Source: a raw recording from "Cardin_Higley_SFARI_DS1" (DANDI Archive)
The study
Widefield calcium imaging of the neocortex in awake, head-fixed mice compares large-scale activity in control, MeCP2 knock-down and MeCP2 overexpression animals. MeCP2 regulates gene expression; its loss causes Rett syndrome and its excess MECP2 duplication syndrome.

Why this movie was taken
It is one of many recordings, not chosen for its content. Female mouse 106, CRISPR control group; no stimulus listed. Dorsal neocortex, both hemispheres from above. GCaMP (470 nm excitation) brightens with pooled activity of many cells; the authors corrected for blood flow. Left: fluorescence, fixed contrast. Right: dF/F against each pixel's clip mean, -3.0% (black) to +3.2% (white), smoothed, dim and noisy pixels damped. Midline and rear-vein changes are likely residual blood signal; mottling is noise. 200 frames, 0 to 59.7 s, 0.3 s apart, each averaging three 10 Hz raw frames; only every 4th image line used, then interpolated. No motion or bleaching correction added; scale unknown; view may be rotated or mirrored. Wheel speed (2 s means): 18-43 cm/s at 0-6 s, 0 at 6-12 s, 5-10 at 12-16 s, then mostly 11-71, with 2 at 46-48 s. Face movement: 12-41 on a 0-100 session scale.

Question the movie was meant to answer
How does cortical fluorescence vary over space and time in an awake control mouse, and does it relate to running or face movement?

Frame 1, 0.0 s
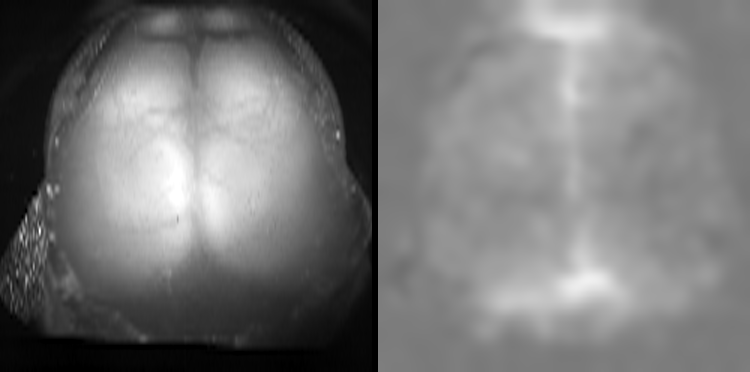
The dorsal neocortex of an awake mouse is seen from above, its two hemispheres split by the midline, with the paired lobes at the narrow end probably the olfactory bulbs, so that end is anterior. Motor and somatosensory areas should lie toward the front and side, visual areas toward the back, and retrosplenial cortex beside the posterior midline. When neurons fire, calcium enters and binds GCaMP, so each patch reports the pooled activity of many cell bodies and neuropil, smoothed by the indicator's slow decay. The bright medial posterior patches in raw fluorescence reflect expression, optics and resting calcium as well as activity. In other mouse studies, running and facial movement accompany arousal, when neuromodulators and motor feedback shift activity across much of cortex; the recording tests whether this control animal's cortex follows them.

The mouse is running now, yet its cortex sits close to the clip average, with only faint, patchy departures and no clear regional wave. Because it runs for most of the clip, that average is itself largely a running state, so near-neutral does not mean silent. The strongest increases follow the midline and the front and rear margins, where large venous sinuses run, and are probably residual blood signal rather than neuronal firing.

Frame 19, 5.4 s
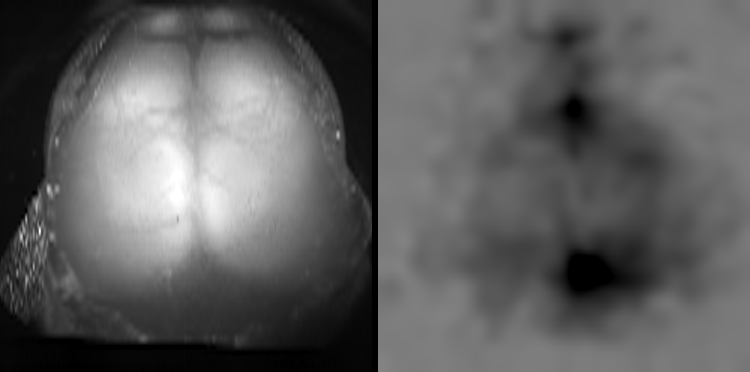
The cortex fluctuates weakly while the mouse runs, then dims across both hemispheres near the end of the bout. For the first 3 s, the lateral and central areas dip and recover together on the two sides. From 3.3 to 4.2 s posterior cortex, probably including visual areas, holds about 1 to 1.5% above its mean, with frontal cortex also raised. It is near average again by 4.8 s, so the wheel movement brings no sustained regional response.

At 5.1 to 5.4 s, much of central and posterior cortex falls 1 to 1.5% below its mean, with lateral cortex falling less. Pooled firing may be dropping as locomotor drive and arousal fade, but the wheel speed is averaged over 2 s, so it cannot show whether dimming precedes stopping.

The rear venous confluence supports caution: it is strongly positive until 4.5 s, then strongly negative by 5.1 s, with a second dark focus on the anterior midline. A vein-centred reversal this fast is probably a blood signal. In other mice, running lowers haemoglobin in the veins draining to the sagittal sinus (PMC11931294), so the sinuses may be refilling as running ends, which could also darken the cortex around them.

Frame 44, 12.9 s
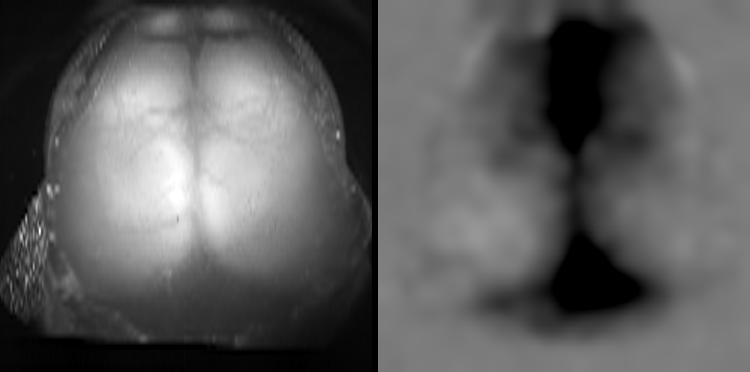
While the mouse rests, its central cortex stays switched down, although the loss is regional rather than a uniform shutdown. The dimming lifts only briefly at 6.6 s and returns by 6.9 s. From 6 to 12 s, with the wheel stopped, central cortex averages about 1.5% below its mean on both sides, posterior cortex 0.7 to 1%, and lateral cortex almost nothing.

The loss is clearest in a matched pair of patches beside the midline, present throughout the rest and still there at 12.9 s. They probably lie in limb or trunk sensorimotor cortex, where stopping would remove motor drive and sensory feedback. In other mice, limb motor cortex becomes more depolarised with running speed while barrel cortex does not (PMC5883328), which fits this pattern. Anterolateral cortex brightens slightly at 8.4 to 8.7 s, perhaps reflecting face or whisker activity, although face movement averages low (12 to 15) from 6 to 12 s.

The midline and rear venous deficit grows through the rest and widens sharply at 10.5 s, when about two thirds of the cortex is also more than 1% low. Its vein-centred shape suggests residual blood signal, so medial frontal dimming cannot be read as reduced firing. The paired patches lie off the sinus, but part of their loss could still be blood. At 12.9 s, with the wheel turning slowly, posterior cortex on one side is back at its mean.

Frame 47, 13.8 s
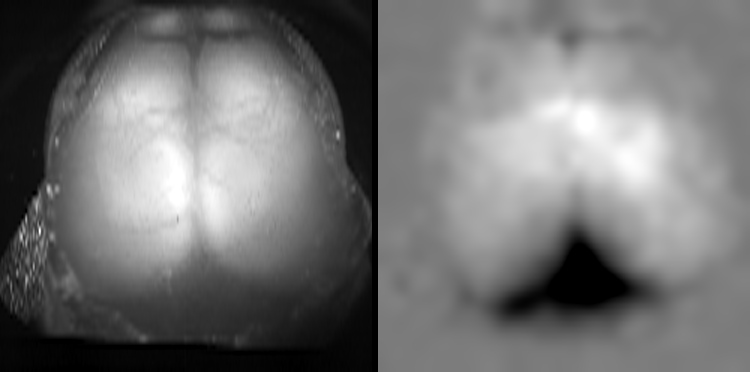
The central cortex of both hemispheres switches on together, the first strong, widespread rise of the clip. It is still low at 13.2 s, then at 13.5 s rises just above its mean on both sides while the frontal areas and anterior midline are still dark. By 13.8 s it is 2 to 3% above its mean, and posterior and frontal cortex rise less.

The brightest tissue includes the probable limb and trunk sensorimotor areas that were low during rest, with a stronger lateral focus in one hemisphere. As the wheel is turning slowly, this is probably a burst of pooled firing from stepping or a posture change, through motor drive, limb feedback and arousal. The 2 s speed average cannot show whether movement came first.

The anterior midline reverses from strongly negative to strongly positive in the single step to 13.8 s, so blood may add to the medial peak. The central rise away from the midline starts one step earlier, and the rear venous deficit persists, which favours a neuronal contribution there.

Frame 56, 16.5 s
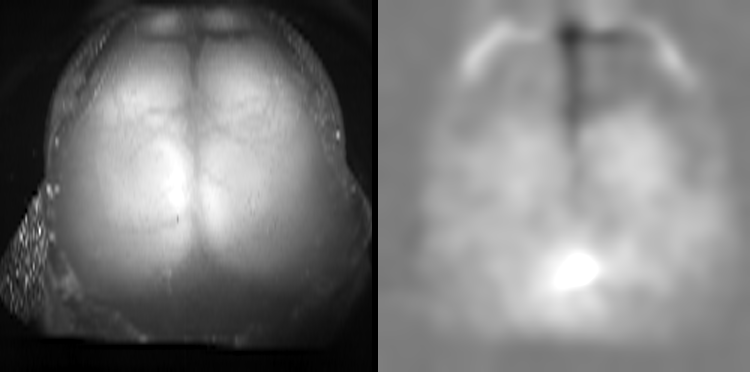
The burst that began in central cortex spreads backward, fades, and is followed by a second rise as the mouse moves toward faster running. By 14.4 s the central peak has softened while posterior cortex, including probable visual areas, has brightened on both sides. This suggests sensorimotor activity first, then broader recruitment by arousal or visual and motor feedback, although the shrinking rear venous deficit may add to the change near the midline.

Frontal cortex dims first, at 14.7 s, and one hemisphere stays brighter through 15.0 s. Both are near average by 15.6 s, so the burst is transient even though the wheel is still turning slowly. Central and posterior cortex are up again at 16.2 to 16.5 s, probably with the speed increase, but the 2 s averages cannot set the order.

The rear venous confluence flips from strongly negative at 15.9 s to clearly positive one step later, and passes the display maximum by 16.5 s, while bright rims line the anterolateral margins. In other mice the large draining veins lose haemoglobin soon after running starts (PMC11931294), so a venous change with the speed increase is plausible and could inflate this second rise near the midline.

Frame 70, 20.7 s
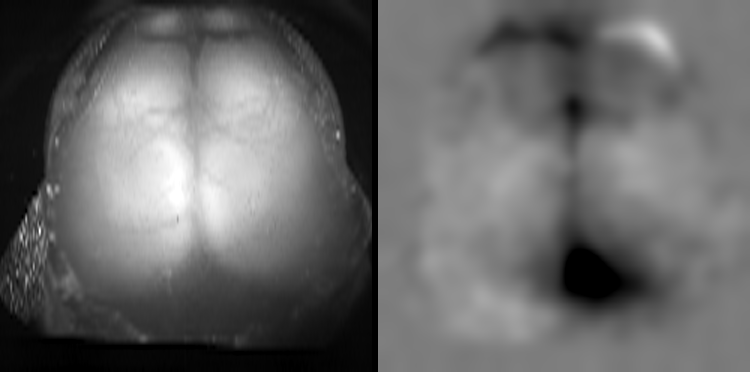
The second rise becomes the cortex's largest and longest lift so far, strongest posteriorly, in a stretch when the wheel averages about 50 cm/s. At 17.1 s posterior cortex on both sides, covering probable visual and retrosplenial areas, is about 3% above its mean, central and lateral cortex 1.5 to 2%, and frontal cortex about 1%. In other mouse studies, running and arousal excite primary visual cortex, so increased pooled firing is plausible. The lateral spread goes well beyond the venous confluence, but its centre merges with that vein and exceeds the display range, so the neuronal share is uncertain.

The response decays over about 2 s. Posterior cortex is still 2% up at 18.0 s and about 1% up at 19.2 s, and central cortex remains raised until 20.4 s. The venous focus outlasts most of the posterior cortical rise.

That focus reverses to strongly negative between 19.8 and 20.4 s, as the wheel average falls to about 11 cm/s for the next 2 s; the midline then darkens and the two anterior rims take opposite signs. A change in venous filling as the mouse slows is a likely cause. Lateral and central cortex stay modestly raised on both sides at 20.7 s.

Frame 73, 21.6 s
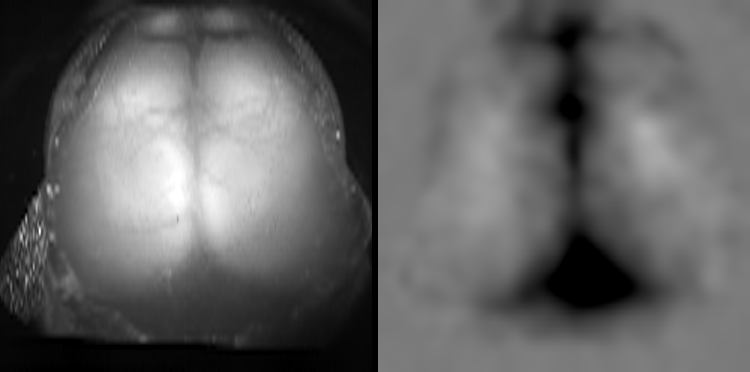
The venous system now dominates the picture while lateral cortex stays modestly active and the mouse has slowed to about 11 cm/s on average. At 21.0 s the anterior midline deficit deepens abruptly, and by 21.3 s a dark band follows much of the sagittal sinus. The rear deficit then broadens and becomes more symmetric, sending arms outward along what are probably the transverse sinuses. More blood in these large veins would absorb more light, and the blood-flow correction may not fully remove that.

The negative signal came as the mouse slowed, as it also did when the mouse first stopped. In other mice, haemoglobin in the draining veins falls early in running (PMC11931294), so these veins may refill when running eases. The opposite-signed anterior rims largely fade by 21.6 s while the sinus deficit persists.

Lateral cortex remains slightly above average on both sides, with a brighter focus emerging in one hemisphere by 21.6 s. Lying away from the sinuses, this probably reflects sensorimotor firing, perhaps limb or whisker related. The darker cortex beside the midline cannot be read as silenced.

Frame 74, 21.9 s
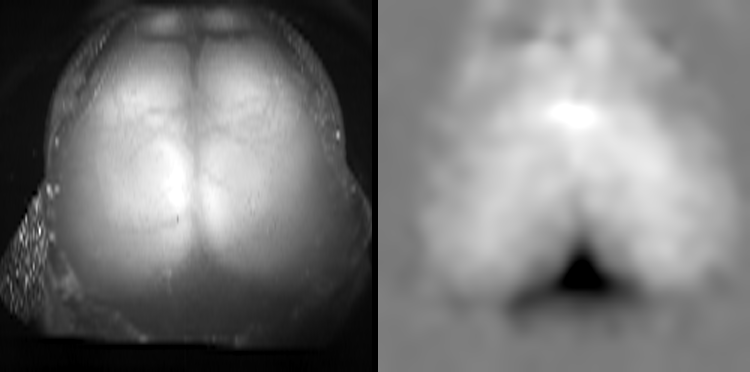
Much of the dorsal cortex brightens within a single 0.3 s step, the largest cortex-wide jump so far. Both hemispheres climb together from frontal to posterior areas, strongest across central cortex, where one hemisphere already had a focus at 21.6 s, and clear in posterior lateral cortex. GCaMP can rise this quickly when many neurons fire together, so an arousal-linked burst is plausible, perhaps set off by a change in gait, posture or face movement. Wheel and face movement both average higher over the next few seconds, but those averages are too coarse to identify the trigger.

The anterior midline reverses from strongly negative to about the display maximum in the same step, while the rear venous deficit only shrinks. The sinus therefore does not change as one unit. The brain's outlines show no shift large enough to produce this, so a rapid venous change is the likelier artefact, and it may inflate the medial rise. The lateral increase, far from the large veins, is the best candidate for real firing.

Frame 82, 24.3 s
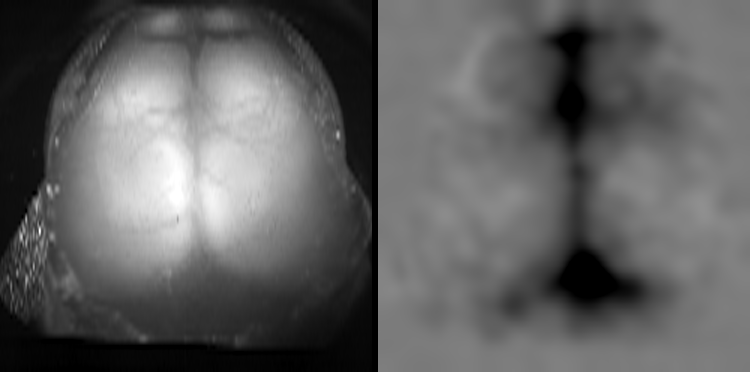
The widespread burst proves brief, and it drains from the front and sides toward the centre. At 22.2 s central cortex is still highest, about 2% above its mean on both sides, with posterior cortex close behind. Frontal and lateral cortex are near average by 22.5 to 22.8 s and posterior cortex by 22.8 s, while central cortex is still about 1% up. Unlike the 13.8 to 14.4 s burst, this one therefore leaves no posterior activity outlasting the centre. Much of the fall could be calcium clearing and GCaMP decay.

Central cortex rises again on both sides at 23.1 s, and at 23.4 s one hemisphere reaches about 2%, with lateral and posterior areas there raised too. Probable sensorimotor areas are perhaps re-engaged as the mouse speeds up, but the anterior rims and rear confluence brighten at 23.4 s too, so blood signal may contribute to this asymmetry.

The anterior midline and rear confluence are negative again by 23.7 s, and the whole sagittal sinus deepens by 24.3 s, probably from venous filling. Lateral cortex stays slightly raised at 24.0 s and reaches average by 24.3 s, so the deep medial loss is not a cortex-wide drop in firing.

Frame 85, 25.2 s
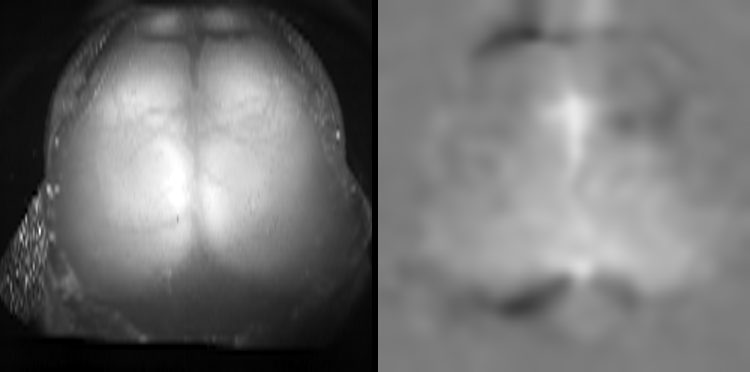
Posterior and central cortex rise again on both sides as the sagittal sinus deficit clears from front to back. By 24.6 s the anterior midline has lost most of its darkening while the rear confluence is still strongly negative. The cortex around it is modestly raised, most evenly at 24.9 s, and by 25.2 s the increase leans toward the rear margin, over probable visual and retrosplenial areas. Arousal or visual and motor feedback during running could drive this firing, and the backward lean resembles earlier bursts.

The anterior sinus turns positive at 24.9 s and the centre of the rear confluence follows at 25.2 s, leaving dark arcs along the probable transverse sinuses. Venous emptying or slight brain movement could therefore create part of the medial rise and its backward lean; the lateral posterior increase is more convincing.

Frontal cortex does not join in strongly, and an anterolateral patch in one hemisphere stays below average from 24.6 s, perhaps reflecting locally reduced sensorimotor firing or displacement.

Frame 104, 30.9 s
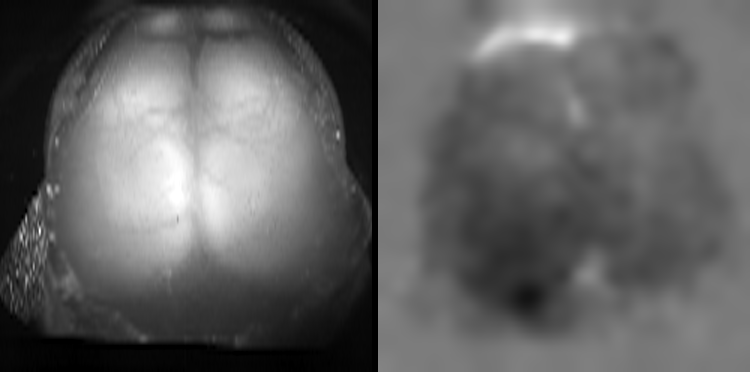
The cortex now swings between widespread rises and falls while the mouse runs, so its activity does not simply follow locomotion. A broad rise peaks at 25.8 s, when central cortex is 1.5 to 2% and frontal cortex 1% above its mean. It fades by 27.0 s, and by 27.9 to 28.5 s both hemispheres are 0.5 to 1% low from front to back. The fall begins in the clip's fastest 2 s, averaging 71 cm/s, and continues as the wheel slows. The sagittal sinus is nearly neutral at 28.2 s and the rear confluence slightly positive, so venous darkening alone does not explain this fall. Pooled firing has perhaps dropped with a dip in arousal, although imperfect blood-flow correction could also dim the cortex broadly.

The hemispheres then diverge from 28.8 s: posterior cortex is dark on one side, and at 29.1 s central and lateral cortex on the other is slightly raised. That other hemisphere jumps at 29.4 s to about 1.5% in central and posterior areas. Both are raised by 30.0 s, most over probable visual areas, then low again by 30.6 to 30.9 s, deepest in the hemisphere that was darker before. That hemisphere also carries a bright anterior rim and a dark focus near its probable transverse sinus, so blood signal probably exaggerates the asymmetry.

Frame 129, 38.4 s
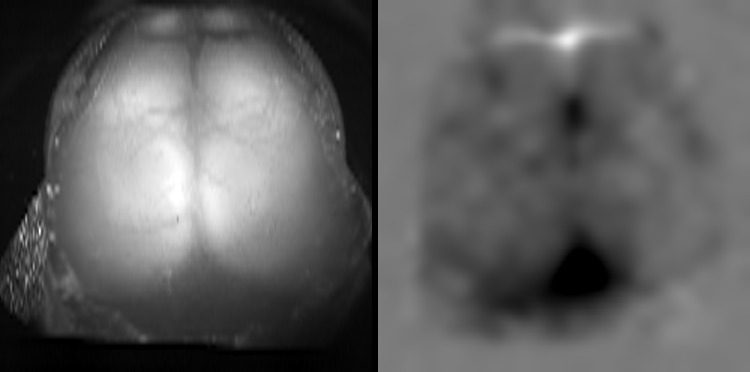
The cortex sinks further before its next brief burst, then spends several seconds at or below average. At 31.2 to 31.5 s both hemispheres are low from front to back, about 2% posteriorly and 1% frontally, while the wheel averages only 23 cm/s. By 32.1 s both have rebounded, with central and frontal areas raised and a stronger focus in one hemisphere, probably sensorimotor cortex engaged by limb activity as the mouse speeds up. The rear confluence is deeply negative at that moment, so the cortical rise does not simply follow that vein, although the bright anterior sinus may inflate its medial part.

Most cortex is near average by 33.3 s, and a sharp dip of about 1% crosses both hemispheres at 34.8 s, after the mouse has slowed to an average of 12 cm/s. The anterior midline and rear confluence flip from positive to strongly negative in the same step, so venous blood probably deepens this dip; lower motor drive could add to it. The cortex is back to average by 35.4 s.

A shallower low spell of 0.5 to 1% runs from 37.2 to 38.4 s, although the wheel averages 43 cm/s until 38 s. By 38.4 s the rear confluence and anterior midline are strongly negative while most cortex is only modestly low, so the two vary partly independently.

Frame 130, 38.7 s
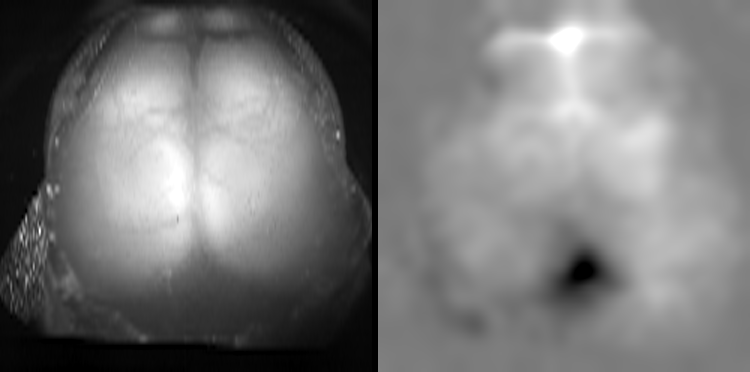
The cortex jumps from modestly below average to clearly above it within one 0.3 s step, ending the low spell in another burst shared by both hemispheres. Central cortex rises most, by 2.4 to 2.7%, with a strong lateral focus in one hemisphere, while posterior lateral areas rise less and frontal cortex is uneven. This central lead resembles the bursts at 13.8 and 21.9 s, so probable limb and trunk sensorimotor areas are perhaps firing together first, driven by a change in gait or posture, or by arousal. Activity-driven blood flow usually changes over a second or so, too slowly to explain this step.

The anterior midline again reverses from strongly negative to positive, and the anterior rim brightens further. The brain's outlines barely shift, so a fast change in the veins is the likelier cause, and it probably inflates the medial rise. The rear confluence stays negative though smaller, and the lateral focus lies away from both veins, making it the best candidate for real sensorimotor activity.

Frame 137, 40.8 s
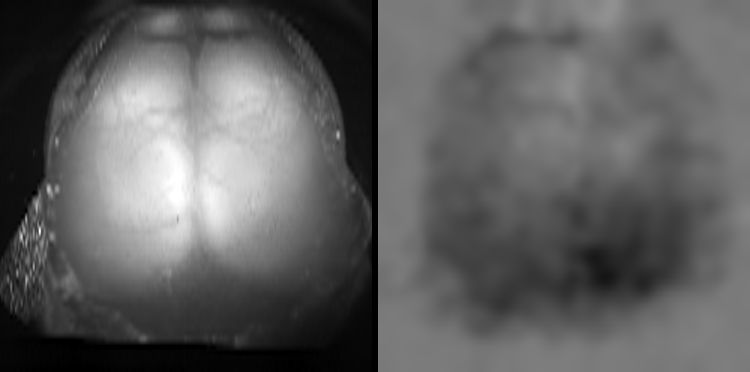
The burst travels from central to posterior cortex, and a trough then follows in the same order. Both hemispheres peak at 39.0 s, most strongly in probable limb and trunk sensorimotor areas; by 39.3 s these have softened while posterior lateral areas, probably visual, stay high, and most cortex is near average by 39.6 s. This repeats the central-to-posterior order at 13.8 to 14.4 s, so sensorimotor firing probably leads and arousal or visual feedback recruits posterior areas.

Lateral central cortex then dips on both sides at 40.2 to 40.5 s, while the midline and rear confluence are positive, so sinus darkening does not explain that dip. At 40.8 s most of the cortex is low, deepest posteriorly in one hemisphere. Reduced firing after the burst is plausible; incompletely corrected blood inflow, lagging by a second or so, could also trace the burst's path. The abrupt last step, as the rear confluence turns dark, leaves room for brain movement too.

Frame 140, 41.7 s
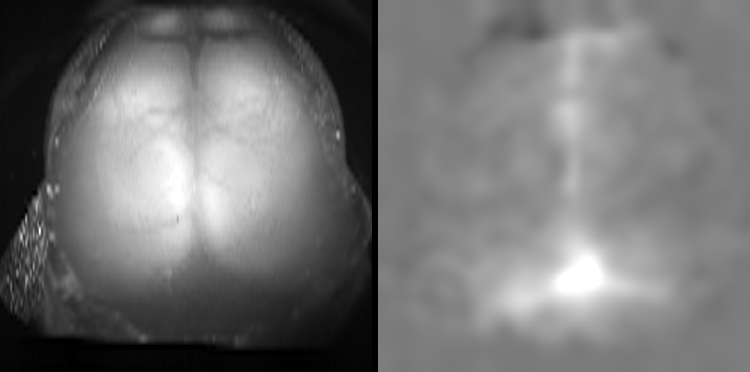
The venous system swings the other way and stands out from a cortex that is quietly returning to average. At 41.1 s the rear confluence, dark one step earlier, turns strongly positive together with a spot on the anterior midline. By 41.4 s a thin bright line follows much of the sagittal sinus between them, and by 41.7 s the confluence exceeds the display range, with arms along the probable transverse sinuses. This is the 21.6 s pattern with its sign reversed, and it comes as the wheel averages 52 cm/s rather than 11. Faster running, in which other mice's dural vessels constrict (PMC4181491), may leave less light-absorbing blood in these large veins.

Cortex is still 0.4 to 0.9% low at 41.1 s, least in the frontal and central areas, and recovers over the next 0.6 s to about average or just above, so no new burst of firing is evident. The one-sided part of the posterior dip disappears in the same single step in which the confluence flips, which makes blood a likelier cause of that asymmetry than reduced firing. Both sides remain about 0.8% low for one more step, so a shared dip in firing is still possible.

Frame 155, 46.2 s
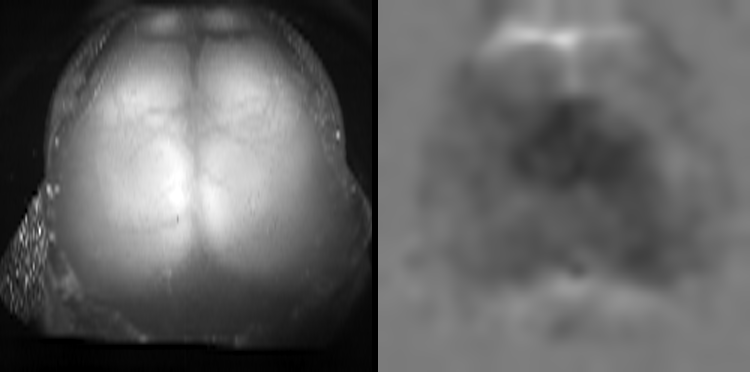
The cortex alternates between low spells and brief recoveries, then falls in its medial centre as the mouse slows to a near stop. At 42.6 s both hemispheres are below average, one much more so over lateral and posterior areas. They recover to slightly above average by 43.8 s and are evenly low again at 44.7 s. The rear confluence stays positive throughout these swings, so its darkening cannot explain either trough. Reduced pooled firing or incompletely corrected cortical blood flow could.

At 45.6 s matched central patches, probably limb sensorimotor cortex, are mildly raised. By 46.2 s a strong deficit spans the medial central cortex of both hemispheres, with weaker dimming behind it. The 46 to 48 s wheel average is only 2 cm/s, and paired areas near here also dimmed during the first rest, so limb and trunk cortex may be losing motor drive and feedback. However, the deficit crosses the midline, the confluence loses its positive signal, and the anterior rim is bright, so blood or brain movement from a posture change probably contributes.

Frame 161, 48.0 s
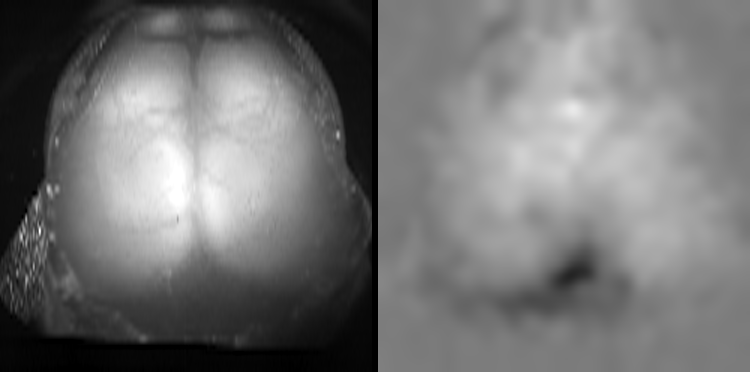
The cortex falls into its deepest cortex-wide trough so far during the near stop, then rebounds within 0.6 s. The central deficit resolves by 46.5 s into matched patches on either side of a less affected midline, which weakens my concern that it simply crossed the midline and supports reduced firing in probable limb sensorimotor areas. These patches deepen at 46.8 s, and by 47.1 to 47.4 s the loss covers both hemispheres, reaching frontal cortex last. Stopping may first remove motor drive and limb feedback, with a broader fall in arousal following.

The anterior sinus and rear confluence also turn strongly negative, so venous filling or movement probably deepens the medial loss. However, most cortex is back near average at 47.7 s while the confluence is at its darkest, so the two separate. By 48.0 s both hemispheres are clearly raised, too fast for blood flow alone; renewed firing as running is about to resume is plausible, although the anterior sinus reversal again suggests some brain movement.

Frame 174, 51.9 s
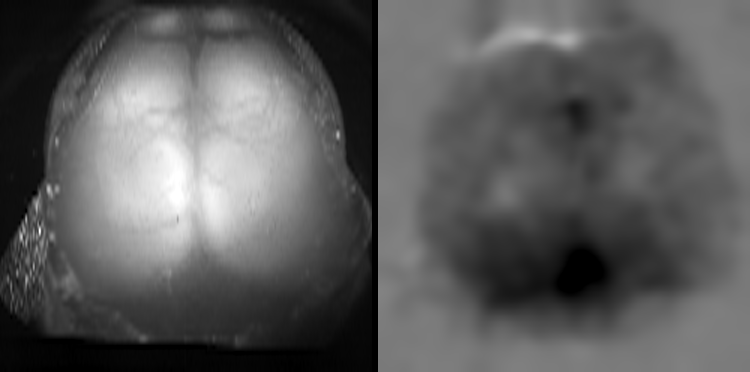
The rebound at 48.0 s proves brief, and the cortex then sinks below average although the wheel averages again indicate running. Most of it is close to average, still up by about half a percent, at 49.2 to 49.8 s, so resumed running brings no strong sustained rise. By 50.7 s lateral central cortex is modestly low on both sides while the sagittal sinus and rear confluence are positive, so sinus darkening does not explain that dip; reduced firing or lagging cortical blood inflow could.

Between 51.3 and 51.9 s a much deeper loss covers posterior cortex on both sides, including probable visual and retrosplenial areas. The confluence reverses from strongly positive to the bottom of the display range, the anterior midline darkens, and the anterior rim flips from dark to bright. This vein-centred combination favours venous filling, perhaps from a posture change or trunk-muscle contraction, over a sudden silencing of visual cortex; the brain's outlines shift too little to cause it. Paired central patches are relatively spared, perhaps because limb sensorimotor firing partly offsets the loss.

